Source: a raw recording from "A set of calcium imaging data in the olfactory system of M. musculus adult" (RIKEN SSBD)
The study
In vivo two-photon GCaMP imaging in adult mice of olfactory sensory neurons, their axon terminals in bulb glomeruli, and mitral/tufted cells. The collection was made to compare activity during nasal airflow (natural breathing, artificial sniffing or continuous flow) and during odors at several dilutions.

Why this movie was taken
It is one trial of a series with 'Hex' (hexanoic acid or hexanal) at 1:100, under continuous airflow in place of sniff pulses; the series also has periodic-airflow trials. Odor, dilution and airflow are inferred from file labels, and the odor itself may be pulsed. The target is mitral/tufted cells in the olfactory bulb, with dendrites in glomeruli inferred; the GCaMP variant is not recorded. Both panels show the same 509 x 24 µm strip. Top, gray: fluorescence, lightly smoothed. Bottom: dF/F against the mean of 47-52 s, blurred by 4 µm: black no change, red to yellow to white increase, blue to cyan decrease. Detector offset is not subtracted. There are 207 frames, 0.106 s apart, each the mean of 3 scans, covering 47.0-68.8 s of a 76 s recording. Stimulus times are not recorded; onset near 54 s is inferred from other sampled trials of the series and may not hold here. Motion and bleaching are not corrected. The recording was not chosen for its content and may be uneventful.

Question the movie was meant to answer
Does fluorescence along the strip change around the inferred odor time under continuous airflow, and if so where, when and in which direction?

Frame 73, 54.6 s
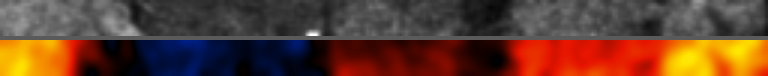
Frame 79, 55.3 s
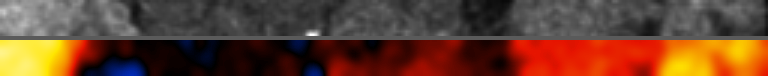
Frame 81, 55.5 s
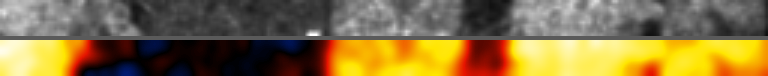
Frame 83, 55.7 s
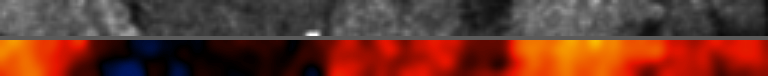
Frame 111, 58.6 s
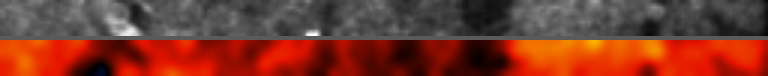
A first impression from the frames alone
The late-recruited glomerular stretch responds, falls silent, then returns stronger across successive pulses. Seen: in frames at a similar point of the cycle (about 0.4-0.5 s after each lead onset) this stretch is about +10% at 55.0 s, near zero at 55.7 s, slightly negative at 56.3 s, about +8% at 56.9 s, and clearly positive at 58.1 and 58.7 s. The earlier notes describe simple facilitation from 56.9 s, but the early response followed by a lapse makes the sequence non-monotonic. Inference: inhibition recruited by the strong first bursts could transiently veto weak input here and then fade as its drivers adapt, while the input itself may also facilitate. The early values are small, so noise is a real alternative.

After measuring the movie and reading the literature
Skipped odor responses, seen in one trial
In one of four trials a weakly responding region of a mouse's smell centre answered the first odor pulse, missed the next two and then came back more strongly, but the one like-for-like repeat showed no such gap, and its cause is unknown.

First, what is missing: inhibition was not tested and cannot be with these movies, and the lapse is absent from the one like-for-like repeat.

The lapse is seen in 1 of 4 movies. The stretch, probably one weakly driven glomerulus of mitral/tufted dendrites (inferred), peaks at +10.5% on the first odor pulse of trial 38, then 2.5, -2.1, 8.3, 9.5 and 19.1% on the next five. Pulses 2 and 3 are no larger than fake pulses placed before odor, while pulse 1 exceeds all 64 of them. Four sub-regions agree and the frames show it by eye. Motion is at most 0.4 pixel, and averaging three scans per frame changes a constant pulse by at most 14%, so processing did not make it.

Is it more than fluctuation? A fixed-window test does not reject steady growth (p = 0.14). Peak level (p = 0.002), peak minus trough (p = 0.024) and a fitted pulse train (p = 0.001 to 0.006 at three lags) do. These tests overlap, the event was chosen after viewing, and the baseline windows are not independent, so I read them as moderate support for a real failure in that trial.

The same tests do not reject steady growth in trial 37 (p = 0.28 to 0.90). Its leading glomeruli behave almost identically (110, 101, 85% against 108, 103, 92% in glomerulus A), so bursts of that size do not by themselves impose a veto. The contrast is not clean: trial 37's early pulses are weak, its fixed-window rise also dips at pulse 2, and the between-trial difference is marginal (p = 0.056). In trial 38 the lapse does not fall below the level just before odor, which gives no positive sign of suppression, though low baseline activity could hide it. The two periodic trials show no lapse but are weak controls, because airflow already drives the stretch.

My best reading is a slowly building, weak response whose early pulses vary by trial, for an unknown reason. Peak level rises in 4 of 4 movies, but mostly because the floor rises: peak-to-trough amplitude increases significantly in only 1 of 4.

Slow build-up is known. PMC8059884, which I opened, reports facilitating, suppressive and biphasic glutamate input across inhalations, a slow rise to hexanoic acid, and recruitment of weak glomeruli at higher concentration. Only the respond-miss-return sequence is left as new, from one trial. The source paper could not be read. More continuous trials of this strip would decide it.

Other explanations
Spontaneous activity added by chance (about 20%): a similar-looking rise occurs before odor near frame 9, and the fixed-window test allows it; but 0 of 64 fake pulses in trial 38 reach pulse 1 and the other tests in a check reject. Inhibition recruited by strong neighbors, then fading (about 12%): neighbors A, D and E respond most in pulses 1-2 and then decline; but trial 37 has nearly the same neighbor amplitudes without the lapse, and the lapse does not go below the immediate pre-onset level. The needed tests (GABA block, glutamate or axon imaging, many trials) cannot be run here. Changed odor delivery on pulses 2-3 (about 5%): neighbors respond normally on those pulses. Optical, motion or processing artefact (about 3%): motion is small, the stretch lags its neighbors, and frame sampling changes a constant pulse's peak by at most 14%.

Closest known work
PMC8059884 (passages opened) is nearest. Same: mouse mitral/tufted glomerular signals over successive odor inhalations can facilitate, adapt, be suppressed or be biphasic (3.5% of pairs); hexanoic acid is an example of a slow facilitating rise; higher concentration recruits slowly increasing responses in weak glomeruli. Differs: glutamate imaging (with calcium in part), averaged trials. Left as new: only the single-trial 'respond, miss two, return' sequence, which I did not find in passages read. PMC6597857 (passages opened): inhalation-linked suppression in mitral/tufted calcium is rare and its detection depends on baseline activity; single inhalations. PMC6397952, PMC4219419, PMC6367436: abstracts only; related to concentration-change coding, diverse output responses and sparse lateral inhibition.

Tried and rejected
Chance alone as the leading account: my first draft relied on the fixed-window test (p = 0.14); peak, peak-trough and fitted-train tests in a check reject monotonic growth in trial 38, so I lowered it. Motion, neighbor scatter and display scaling. Frame averaging: frames are means of 3 scans and pulses come every 5.67 frames; simulated constant pulses keep 86-96% of their largest peak, too little to erase two pulses. The 47-52 s baseline only rescales the trace; the excerpt covers the whole train, but more trials are not available. Periodic trials show no lapse (non-monotonic p = 0.99, 0.95), but are weak controls because airflow already drives the stretch. Measurements against a clean contrast: in trial 37 the fixed-window rise also dips at pulse 2 (2.8%) and pulse 9 (2.0%), and 7 of 64 of its fake pulses reach its pulse-1 peak-trough size, so its early pulses are weak too. The motion step in a check failed and was rerun in a check.

